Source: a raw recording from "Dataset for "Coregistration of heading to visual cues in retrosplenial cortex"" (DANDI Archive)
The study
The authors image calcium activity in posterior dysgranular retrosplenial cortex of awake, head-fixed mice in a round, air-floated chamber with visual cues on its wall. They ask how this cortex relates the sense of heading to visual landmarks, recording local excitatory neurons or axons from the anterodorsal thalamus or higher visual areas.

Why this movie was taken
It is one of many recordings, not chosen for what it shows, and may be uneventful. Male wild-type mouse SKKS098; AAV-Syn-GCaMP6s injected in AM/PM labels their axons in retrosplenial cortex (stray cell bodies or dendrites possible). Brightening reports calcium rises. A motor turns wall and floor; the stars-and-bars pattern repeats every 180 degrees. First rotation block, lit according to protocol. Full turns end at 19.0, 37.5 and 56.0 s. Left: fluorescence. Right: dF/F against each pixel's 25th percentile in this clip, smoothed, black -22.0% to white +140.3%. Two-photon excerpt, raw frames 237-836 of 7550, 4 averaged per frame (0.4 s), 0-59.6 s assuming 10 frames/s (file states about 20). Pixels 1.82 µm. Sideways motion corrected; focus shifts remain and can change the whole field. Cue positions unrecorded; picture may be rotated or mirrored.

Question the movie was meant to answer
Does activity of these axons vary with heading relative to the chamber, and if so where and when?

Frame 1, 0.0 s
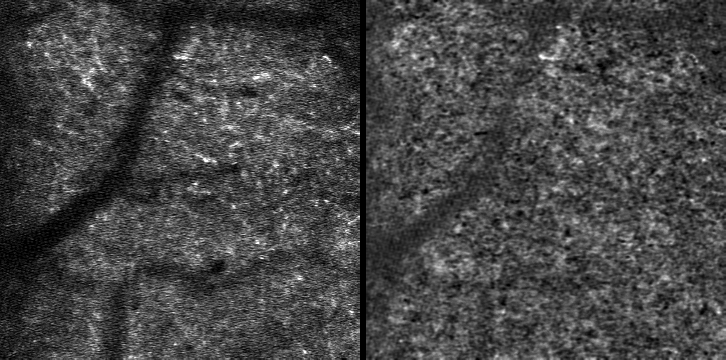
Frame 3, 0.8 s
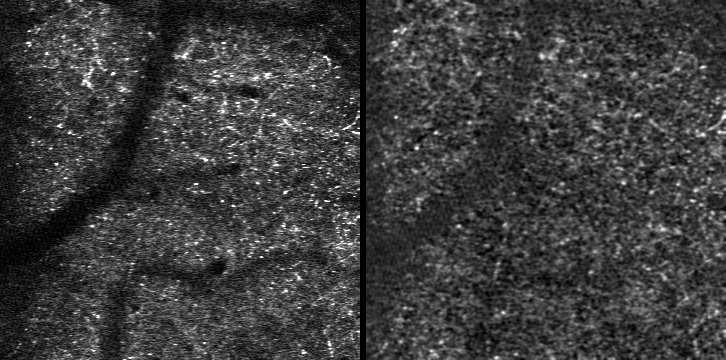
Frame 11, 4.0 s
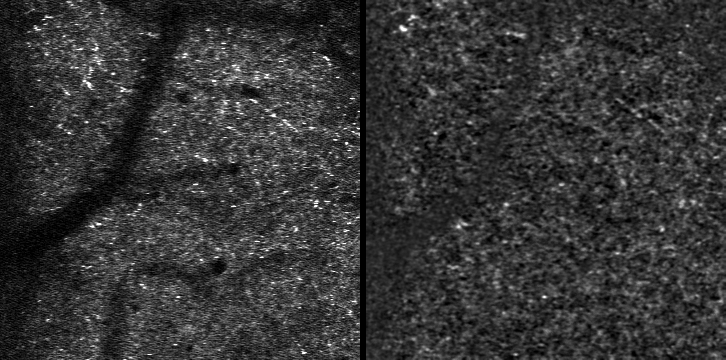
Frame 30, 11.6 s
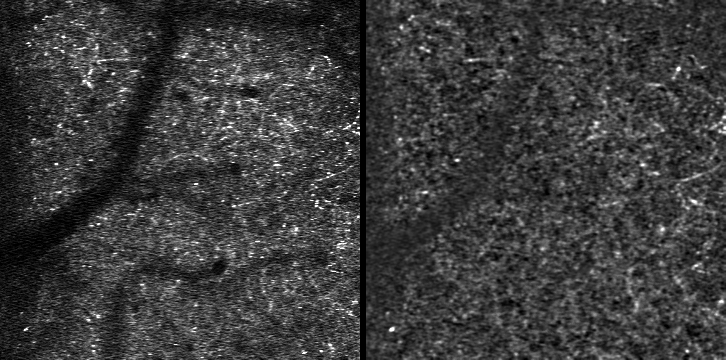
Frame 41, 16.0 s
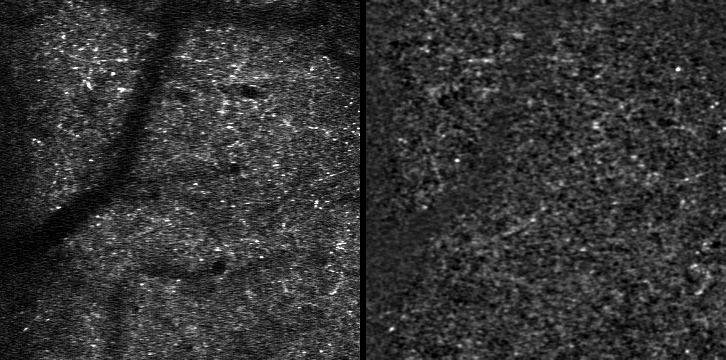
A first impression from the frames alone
AM/PM axons replay an ordered sequence about every half turn, treating opposite headings alike. Frames: the branched oblique process stands out near 8.4, 16.8-18.4, 26.4-27.2 and 54.4 s. The low thin axon is up near 20.8-22.4, 32, 40.8-42.8 and 50.4-52.8 s, and the long upper axon at 42.4 and 52.4 s. My earlier pattern comparison found similarity at 180-degree separations and dissimilarity midway. Knowledge: the wall pattern repeats every 180 degrees, so visually driven axons should do this. Inference: these inputs probably carry the view rather than absolute heading, so retrosplenial cortex would need another signal to separate opposite headings. A repeat locked to eye position, posture or brain movement is not excluded.

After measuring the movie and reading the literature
Visual axons repeat activity every half turn
As a patterned chamber that looks the same from opposite directions turns around a mouse, a minority of axons from its visual cortex become active in a similar order every half turn, as the original study already reported.

The finding is real, correctly explained and already the stated result of the source paper. What cannot be tested here is its cause: these excerpts hold no darkness, gaze, posture or calcium-insensitive signal.

The mouse sits still while a wall of stars and bars, identical on opposite sides, turns around it. Axons arriving in retrosplenial cortex from visual areas AM and PM brighten at different moments of the turn. In the main movie the population pattern resembles itself again at about 9.3, 18.6, 27.6, 37 and 46 s, multiples of a half turn. Opposite headings are as alike as identical ones (0.135 against 0.140), while patterns shifted a quarter turn are anticorrelated, at -0.14. Spots ordered by half-turns 1, 3 and 5 keep that order in 2, 4 and 6.

The repeat belongs to a minority. It passes a 99% shuffle in 157 of 900 spots, or 86 of 595 after removing near-duplicates. The oblique process and upper long axon follow the half turn; the low thin axon does so only after about 17 s; two other segments do not. 'Replay' across the field is too strong.

The rhythm is specific: explained variance is 0.110 at two cycles per turn and about 0.04 at 1.75 and 2.25, with image shift, sharpness and brightness removed. Randomly warped headings rarely match it (p = 0.004). Four-frame averaging and smoothing cannot create this period, and the dF/F panel was not used.

All four stars-and-bars movies, from two mice, show the lock (p from 0.001 to 0.004). Two movies from a third mouse, whose wall is not described as repeating, show little: 712 none (p = 0.999), but 711 a weak component (p = 0.015). They differ in rotation and stability, so they do not prove visual cause.

The simplest account is that these axons carry the passing view. The paper supplies the missing test: AM/PM axons were bimodal with paired cues in the light and lost tuning in darkness, while thalamic axons stayed unimodal, and visual input alone was judged insufficient to set heading. Gaze that follows the wall remains unseparated from the view. Related twofold tuning in rat retrosplenial neurons (PMC9761682) often persists in the dark and is a different phenomenon.

Against perfect equivalence of opposite headings, movies 705 and 703 show extra similarity at full turns, and in 705 almost as many thinned spots favour one cycle as two (18 and 20 above R2 0.3); 704 and 702 do not. With about three turns, chamber asymmetry, posture or movement could explain this.

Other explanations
1) Movement or focus locked to chamber rotation, about 3%. Residual shifts are 0.14-0.21 px SD; nuisances carry at most 0.057 R2 at two cycles in the main movie, but up to 0.122 in 702. Removing them leaves the effect (0.110 and 0.139). Neighbouring spots have mixed phases (cosine 0.05 against 0.03 for all pairs). Small depth changes are not excluded.
2) Eye movement or posture repeating with the pattern, about 5% as main driver. Not measured; loss in darkness shows visual dependence but does not separate view from gaze.
3) An intrinsic 9-10 s oscillation, about 1%. Lag peaks follow each movie's half turn, although speeds differ little.
4) Once-per-turn heading signal as the main pattern: not so in 704 (22 thinned spots with R2 above 0.3 at two cycles, 3 at one), 702 (28, 5) or 703 (38, 4), but nearly equal in 705 (20, 18).
5) Chance or slow drift: under 1%, rejected by frequency specificity, shuffle and warped headings.

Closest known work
PMC10082791 (opened): same dataset, axons, symmetric cues and conclusion, plus darkness and a thalamic comparison. Left as new: nothing of substance, only the preserved order of phases across half turns in 60 s excerpts.
PMC9761682 (opened): rat retrosplenial neurons with twofold and fourfold tuning matching environment symmetry; cell bodies in freely moving rats, often persisting in darkness, so a different phenomenon.
PMC7064342 (not opened, abstract): landmarks anchor mouse retrosplenial activity on a virtual track.
PMC11399390 (not opened, abstract): structure and symmetry codes in rat postrhinal and retrosplenial neurons, not visual axons.

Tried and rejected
A check failed part-way and was corrected in a check. Rejected as sufficient: global brightness, sharpness, residual shifts, template match, neighbouring frequencies, dim pixels, per-spot shuffles, duplicate sampling of one axon and warped headings. My first impression that the upper long axon repeats poorly was wrong once its decline was removed.
Processing: averaging 4 raw frames (0.4 s) and my smoothing blur time but cannot create a 9 s period tied to each movie's heading. I used the fluorescence panel, not the dF/F panel, so the 25th-percentile baseline is not the cause. Choosing spots by brightness uses no heading. The excerpt is only about three turns, so single-axon tuning is weakly determined.
711 and 712 are weak negatives: cue layout not stated, irregular or late rotation, different pixel size, and 3.28 px shift SD in 712. Searches in checks found no separate report on visual axons with symmetric cues.

